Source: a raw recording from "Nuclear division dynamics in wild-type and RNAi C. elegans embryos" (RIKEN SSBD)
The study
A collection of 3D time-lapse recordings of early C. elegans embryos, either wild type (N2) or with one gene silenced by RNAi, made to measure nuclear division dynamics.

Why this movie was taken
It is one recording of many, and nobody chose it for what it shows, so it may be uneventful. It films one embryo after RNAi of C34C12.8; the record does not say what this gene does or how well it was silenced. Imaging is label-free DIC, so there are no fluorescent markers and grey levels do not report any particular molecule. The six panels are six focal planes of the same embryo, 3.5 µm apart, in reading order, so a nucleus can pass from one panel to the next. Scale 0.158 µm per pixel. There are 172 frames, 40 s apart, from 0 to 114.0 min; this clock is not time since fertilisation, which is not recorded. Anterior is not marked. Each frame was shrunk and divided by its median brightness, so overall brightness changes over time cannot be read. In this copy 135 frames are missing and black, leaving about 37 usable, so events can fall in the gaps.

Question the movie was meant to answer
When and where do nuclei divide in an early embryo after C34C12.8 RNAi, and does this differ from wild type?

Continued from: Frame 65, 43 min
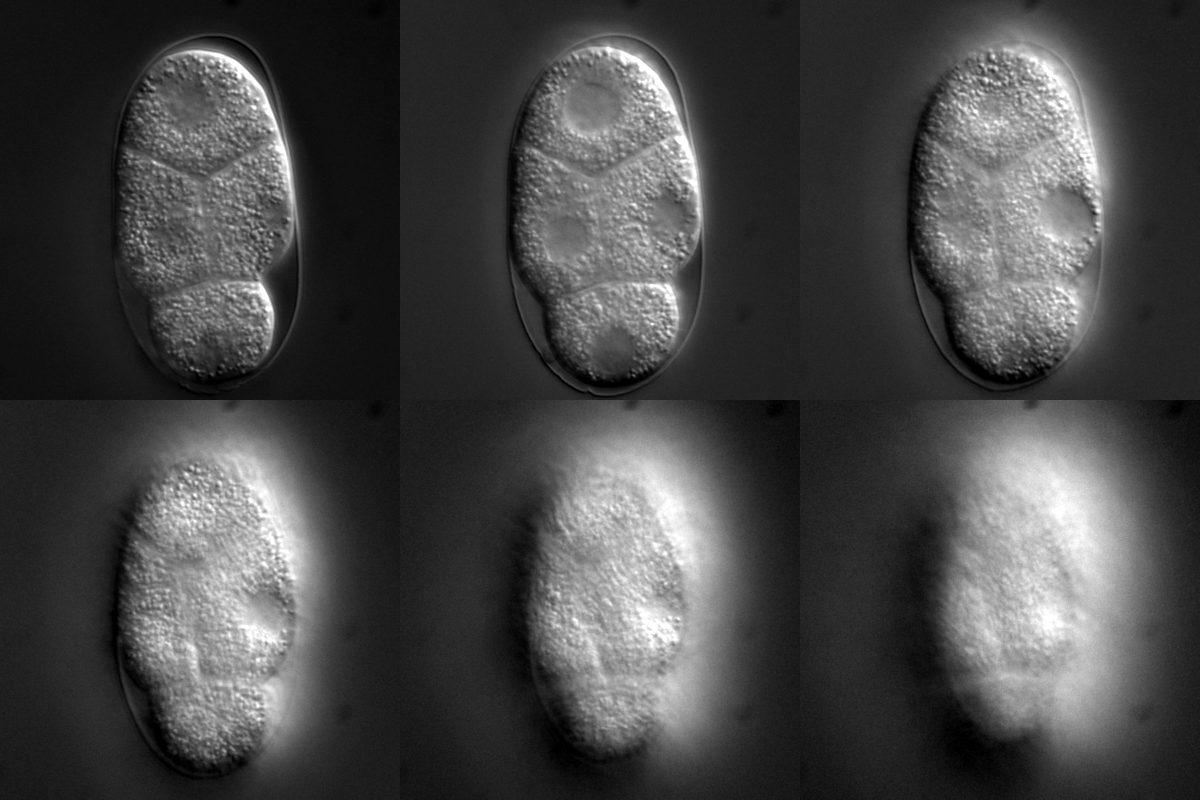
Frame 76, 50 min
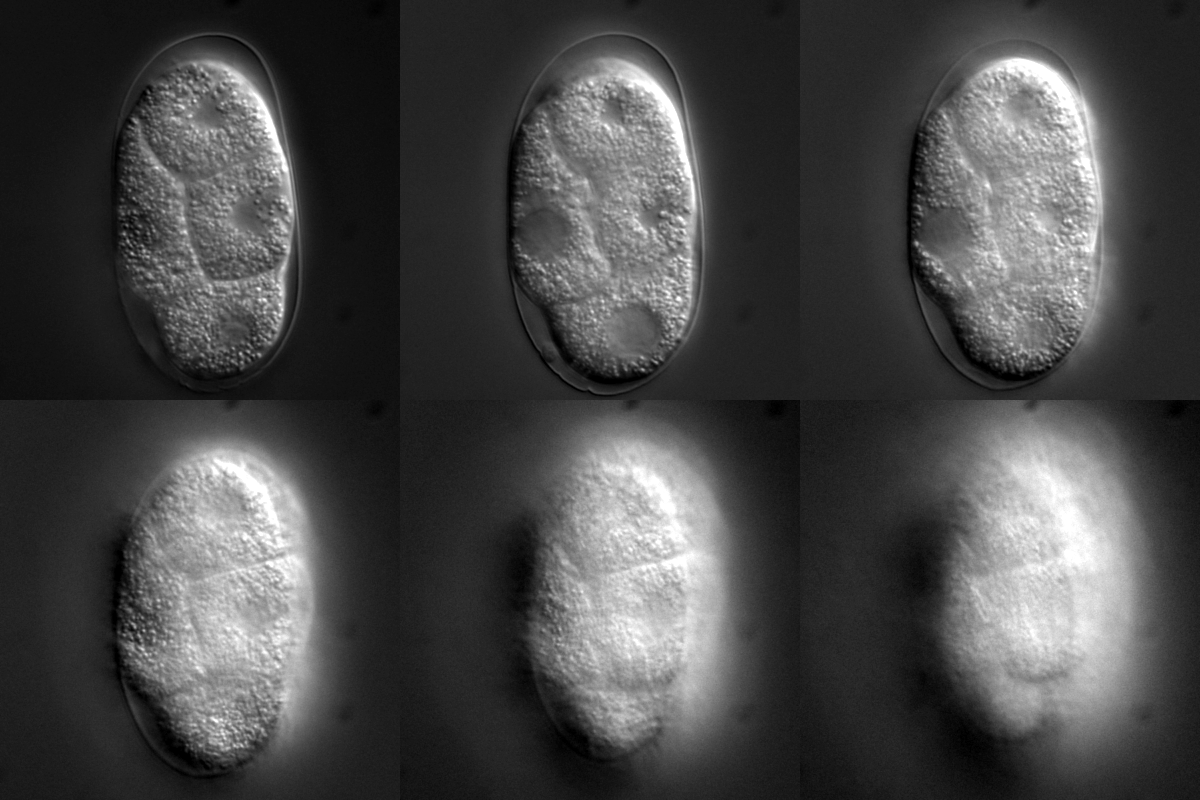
ABa and ABp have entered the next round of mitosis ahead of EMS and P2. ABa's roughly 9 µm interphase nucleus is gone, and small yolk-free patches now recur at nearly the same site across several focal planes in both AB cells. These are probably spindles seen nearly end-on along the depth axis, although newly forming daughter nuclei are possible. No chromosomes or furrow are resolved, and some of each cell may lie outside the imaged depth. In wild type, both AB daughters divide left–right, so the axis fits. The pace again looks slow: about 18 min after AB's anaphase these cells have spindles but no clear segregation, whereas four N2 embryos from the same collection reached this anaphase after 13–14 min.

EMS and P2 keep rounded nuclei, and P2's has grown to about 7 µm, consistent with later cell cycles. P2's nucleus is now more central, weakening my suggestion that its earlier posterior shift prepared division.

P2 has moved toward ABp's flank, closing the gap there and opening one beside EMS, while EMS reaches farther anteriorly. Changing cortical tension and adhesion probably drive this rearrangement. Order and geometry still look wild type.

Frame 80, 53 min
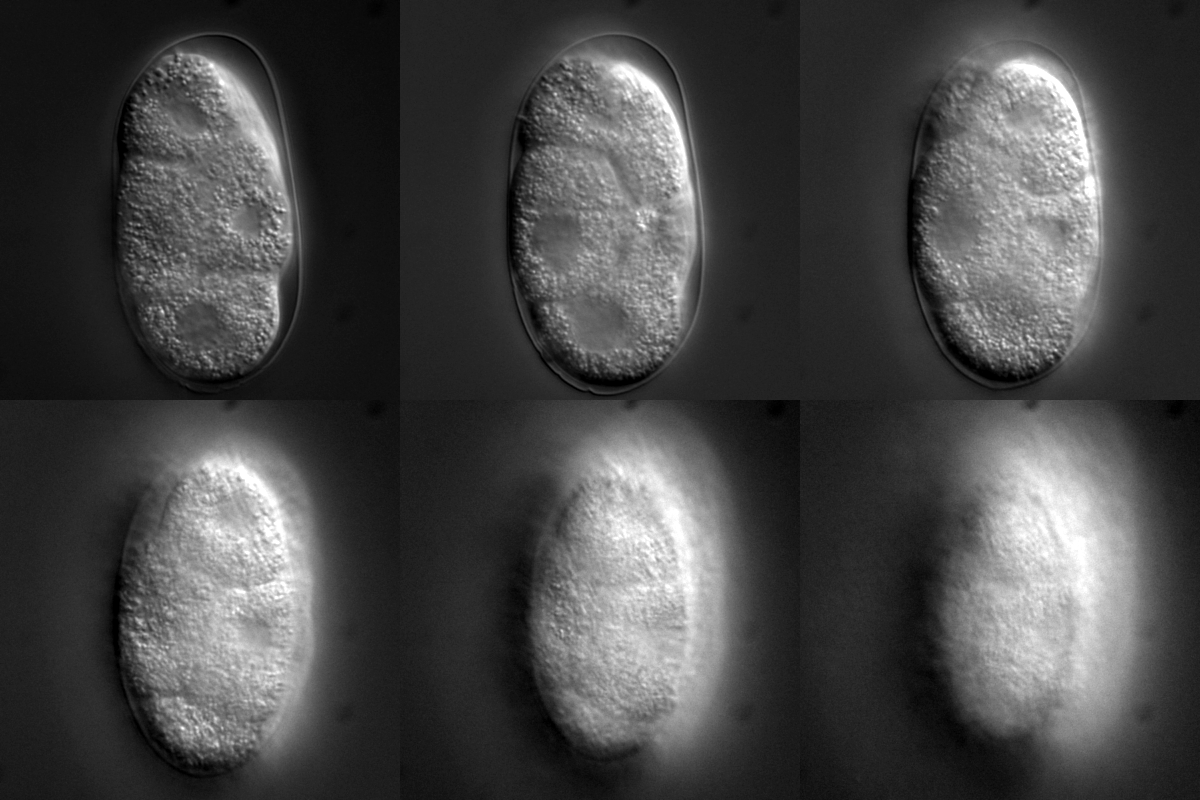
ABa and ABp have probably finished chromosome segregation and are splitting across the depth of the embryo, toward six cells. Each has yolk-free zones two to three focal planes apart, with granular cytoplasm between them. ABa's lie about 10 µm apart overall, the shallower displaced toward EMS; ABp's are nearly stacked, with bright granules at the intervening plane, perhaps near its furrow. This strengthens the end-on spindle reading at 50 min, although complete furrows are not resolved. In wild type, chiral actomyosin flow skews these divisions, helping to establish left–right asymmetry; the viewing side is unknown, so I cannot judge handedness.

EMS's nucleus, crisp at 50 min, is now blurred and uneven, so EMS is probably nearing envelope breakdown. P2 still has a broad clear zone with softer edges, but mitosis is uncertain.

P2's cleft with EMS has closed while a notch opened beside ABp, reversing the earlier shift. AB daughter rounding and spindle elongation probably push the cells around. The AB–EMS–P2 order still looks normal.

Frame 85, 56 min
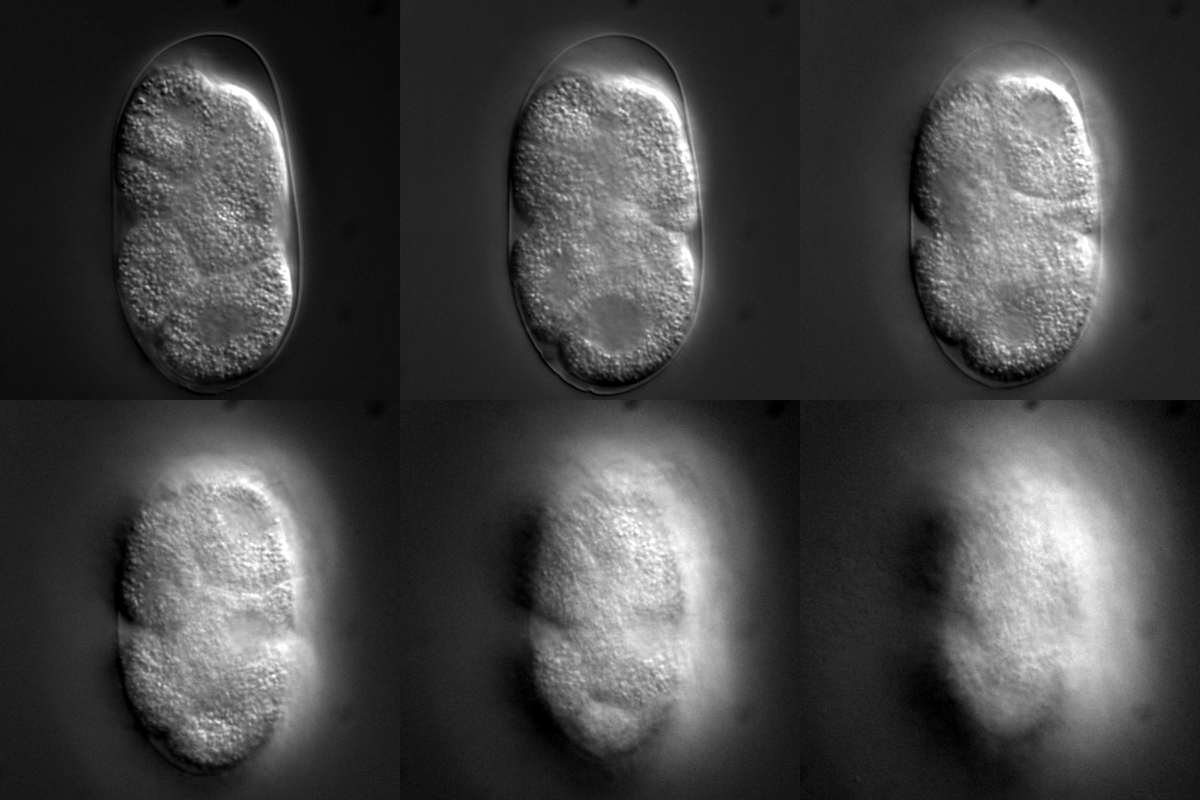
EMS has gone through mitosis and is now cleaving along the anterior–posterior axis, into a presumptive MS and E. Its blurred nucleus shrank to a faint patch by 54 min and then vanished; now a sharp furrow indents EMS's flank at the old nuclear level. The older ABa–EMS notch persists farther anteriorly, so this is probably a new cleavage site, although granular cytoplasm still spans the middle and closure is not resolved. In wild type, Wnt and Src signals from P2 orient EMS's spindle this way and make the P2-side daughter endodermal; fate is not visible here.

The AB divisions have advanced too: a notch between the ABa daughters appeared by 54 min, and the deeper daughter now has a smooth nuclear zone and a rounded border.

P2 keeps a broad oval nucleus about 8 µm wide, so it has probably not yet broken down its envelope. It has shifted away from the presumptive E's flank, opening a cleft there, probably as EMS rounds and elongates. The AB–EMS–P2 order still fits wild type, but EMS cleaves 22–25 min after AB's anaphase, against 18–19 min in two N2 embryos.

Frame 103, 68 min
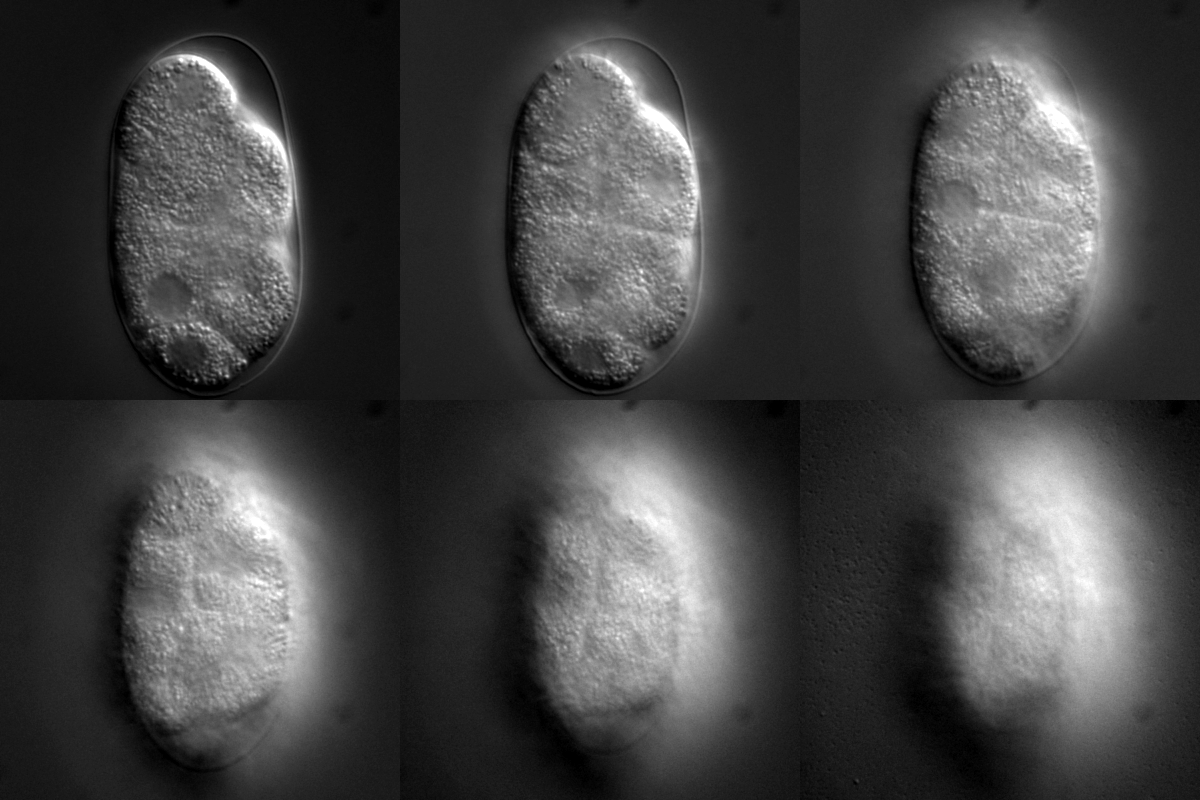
P2 has most likely divided during the gap, leaving a small P3 at the posterior pole beside its larger sister C. P2's nucleus was already softening at 58 min. The tip now holds a cell only about 13 µm wide with its own nucleus, set off by a notch from a granular cell on the former ABp side, probably C, whose nucleus is not resolved. In wild type, PAR asymmetry makes P3 the smaller daughter and places it against E, as appears here.

EMS's division is complete. Round, sharply outlined nuclei about 6 µm across lie on its old flank, one probably E's beside P3 and the other, deeper and farther anterior, MS's. Both are in interphase.

The anterior AB cells instead show blurred clear zones without crisp envelopes, and a deep new notch separates two bulging cells. They are probably in their next mitosis, at least 15 minutes after the last; the notch may be a cleavage furrow or simply rounding. Lineage order still fits wild type.

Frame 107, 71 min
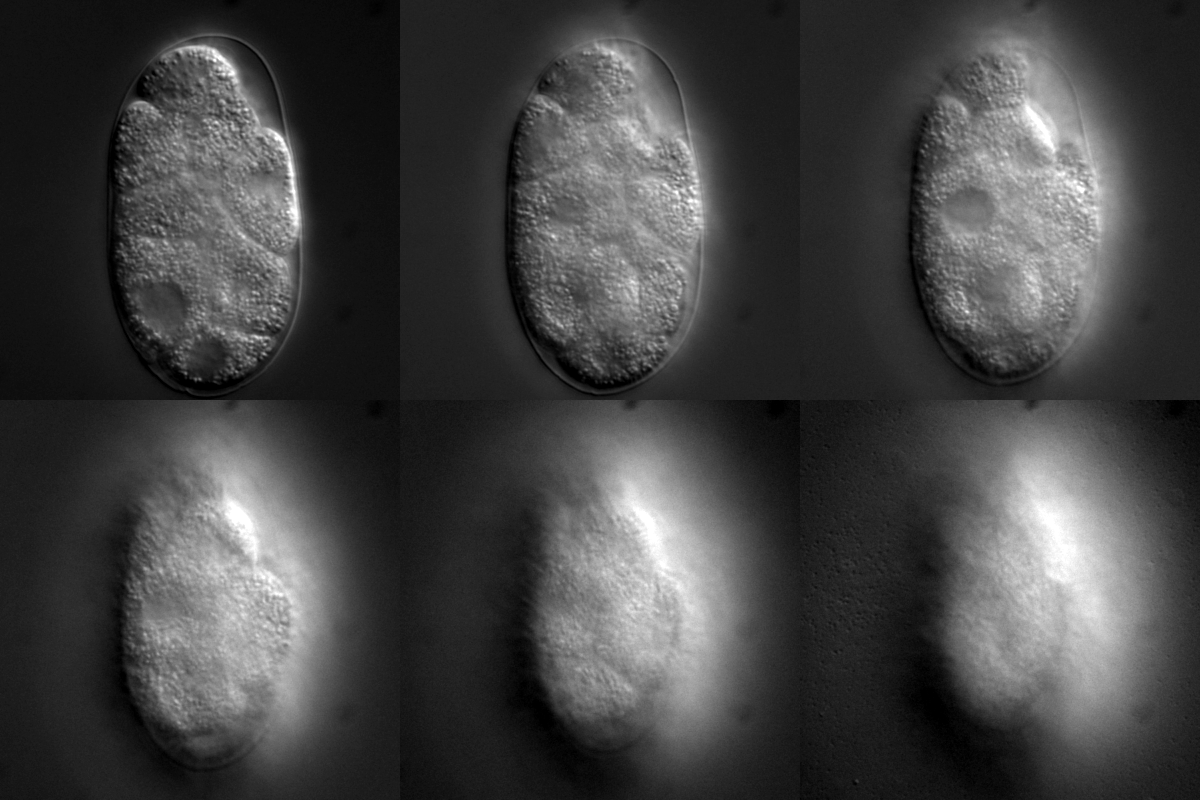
The AB descendants are most likely completing the round of division suspected at 68 min, taking the embryo from eight toward twelve cells. The single anterior notch has become clefts on both flanks, setting off a rounded anterior cap cell from a small new lobe on one side and a well-bordered cell on the other. That flank cell contains a smooth zone, probably a spindle pole or re-forming nucleus. Actomyosin furrows and mitotic rounding would together carve the surface this way; some furrows may be incomplete, and I cannot count every daughter.

MS and E remain in interphase, with nuclei grown from about 6 to roughly 7 µm, consistent with import and DNA replication. A further round nucleus has become distinct deeper in the posterior, probably C's. P3 keeps its nucleus, but the notch beside C has closed as the cells pack together. AB descendants dividing before MS and E fits wild type. The delay has accumulated, however: this round falls 57–61 min after the zygote's envelopes broke down, against 43–44 min in two N2 embryos.

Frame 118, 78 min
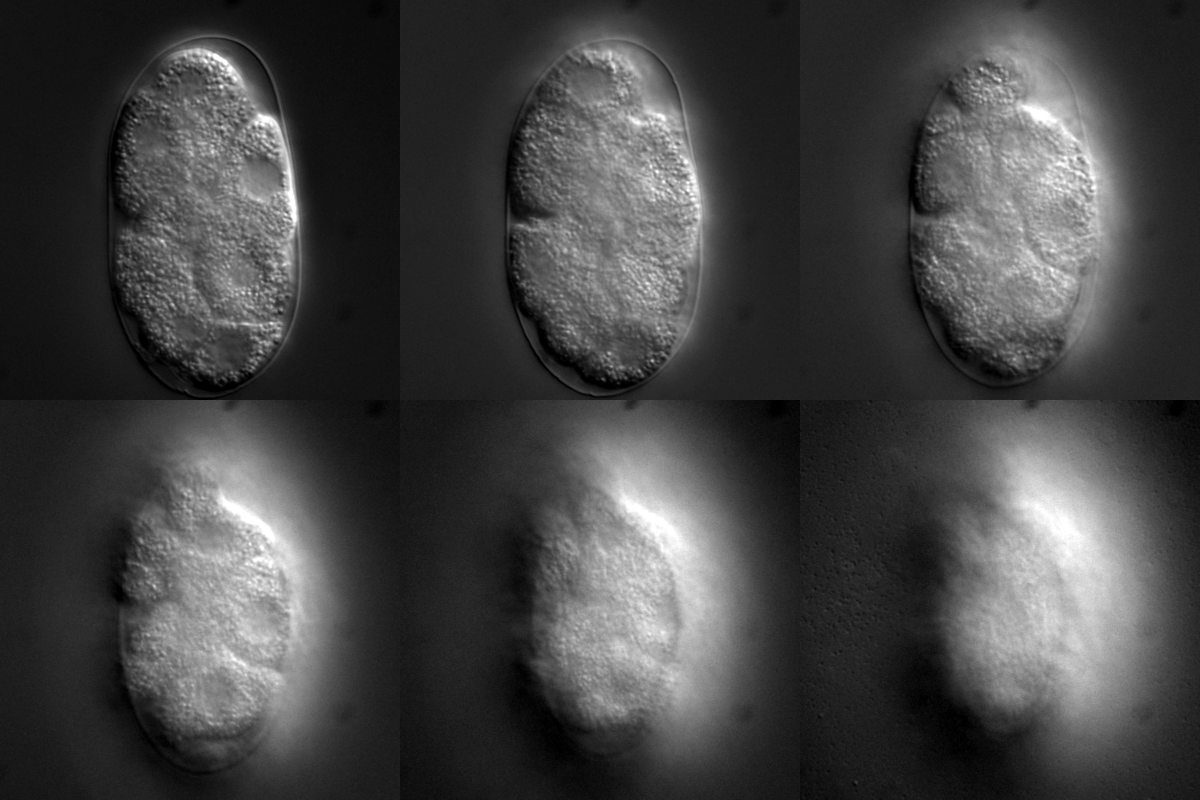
MS and E have most likely entered mitosis, following the AB descendants. MS leads: its nucleus was already losing its sharp edge by 72 min while E's stayed crisp, and neither familiar nucleus remains now. A sharp notch cuts into their flank through at least three focal planes, at MS's old nuclear level, so it is probably MS's cleavage furrow. An MS–E boundary deepened by rounding is the alternative. E's stage is uncertain; a small smooth area beside P3 may be part of its spindle or a daughter nucleus. In two N2 embryos MS cleaves about 17 minutes after EMS; here the interval is 18–24 minutes, so this lineage too appears slightly slow.

The AB daughters have returned to interphase: the flank cell now has a rounded nucleus about 5 µm across, and the cap cell also has a clear nuclear zone. Their clefts have shallowed, most visibly beside the former small lobe, as cortical tension probably falls and adhesion packs the cells together.

P3 keeps a nuclear zone without visible division, and a deeper posterior nucleus, probably C's, persists. The later germline cycle fits the wild-type order.

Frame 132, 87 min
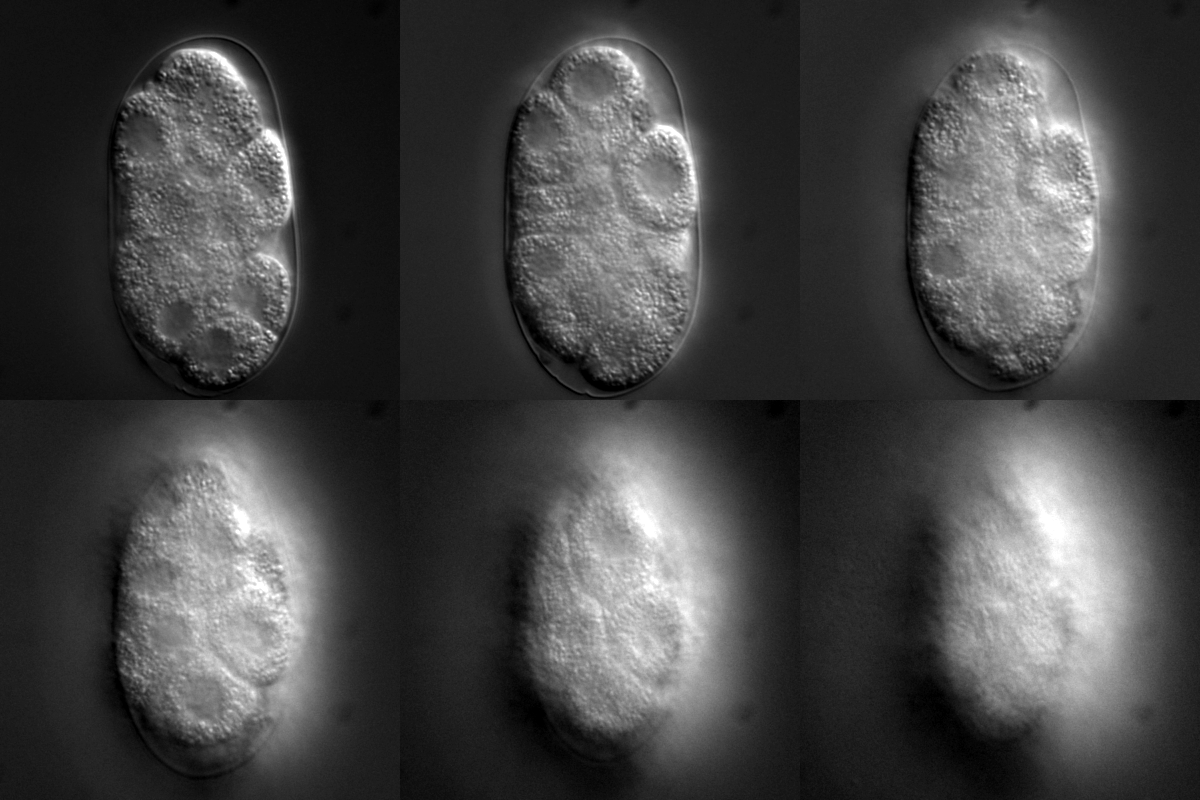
MS and E have most likely finished the division suspected at 78 min. Their flank notch had begun to shallow within a minute, and a continuous cell boundary now crosses that level. Round, yolk-free nuclei lie on both sides of it, so these cells have re-entered interphase, although I cannot tell whether the boundary is MS's completed furrow or the MS–E border. In wild type, the two E daughters soon start gastrulation by apical actomyosin constriction; no inward movement is evident here.

The AB descendants are still in interphase or prophase. The cap and flank nuclei have reached about 6 µm, and the flank cell has rounded away from its posterior neighbour, opening a cleft, so it is probably approaching mitosis. The last round was 17–19 minutes ago; in two N2 embryos the next one comes after about 17.

That posterior neighbour, with a large crisp nucleus at 79 min, now appears smaller, perhaps through division or displacement; its lineage is uncertain. P3 probably remains undivided, but the adjacent nucleus could be an E daughter or a sign that P3 has divided. Cell order and arrangement still fit wild type.

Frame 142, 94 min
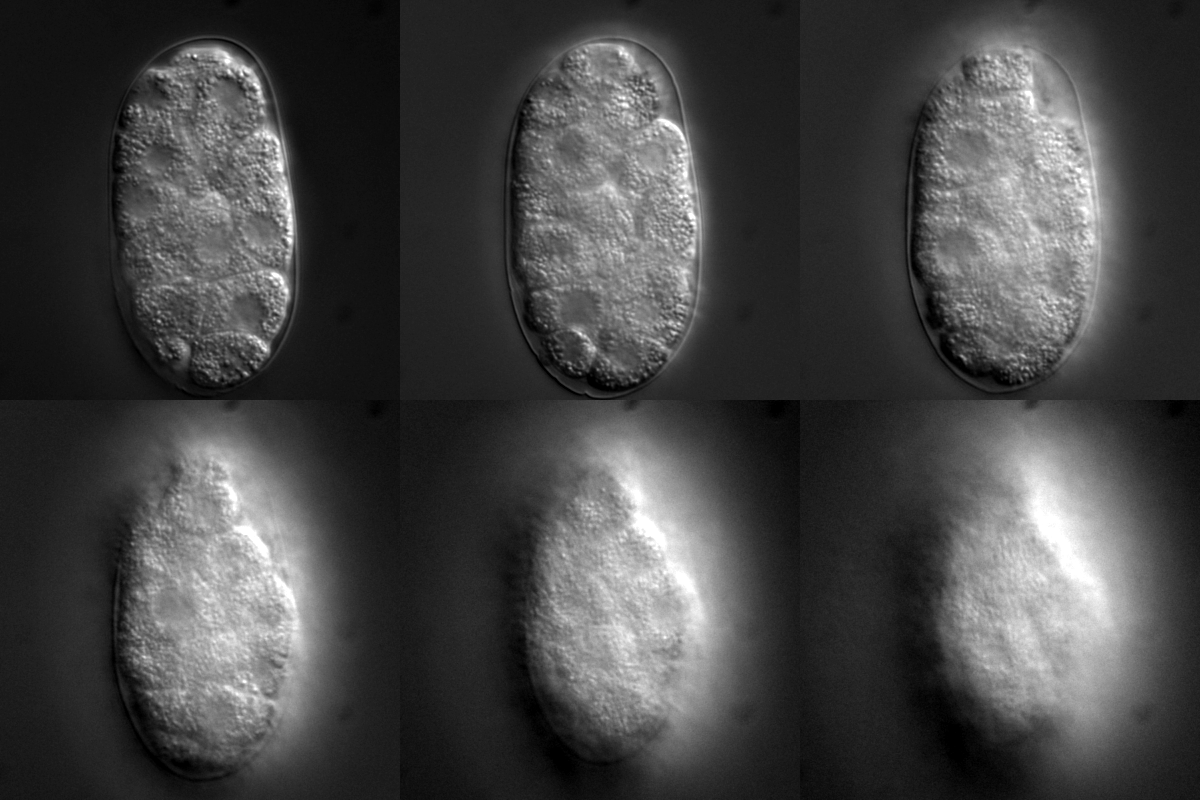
The AB descendants are completing the division expected at 87 min, going from eight toward sixteen AB cells. By 90 min the rounded flank cell had lost its nucleus and stretched along the flank from about 18 to 23 µm, with a smooth patch near its posterior end, so it was most likely in anaphase or cleaving. A round nucleus had already re-formed in a more central cell, which is therefore probably not its daughter. By 93 min the flank cell is replaced by smaller cells, and several small yolk-free nuclei occupy the anterior half, where the cap had one large nucleus. These cells are splitting without growing. This round comes about 20 minutes after the last, against about 17 in two N2 embryos, so the AB lineage remains slow.

The flank cleft has closed as the daughters spread and adhere. Two neighbouring nuclei could belong to E daughters, but no ingression is resolved.

P3 has probably divided too: its nucleus was no longer visible at 90 min, and by 93 min a cleft at the posterior tip separates a small, rounded profile from a larger granular cell, presumably P4 and D. A bleb or a cell cut near its edge remains possible. The order still fits wild type.

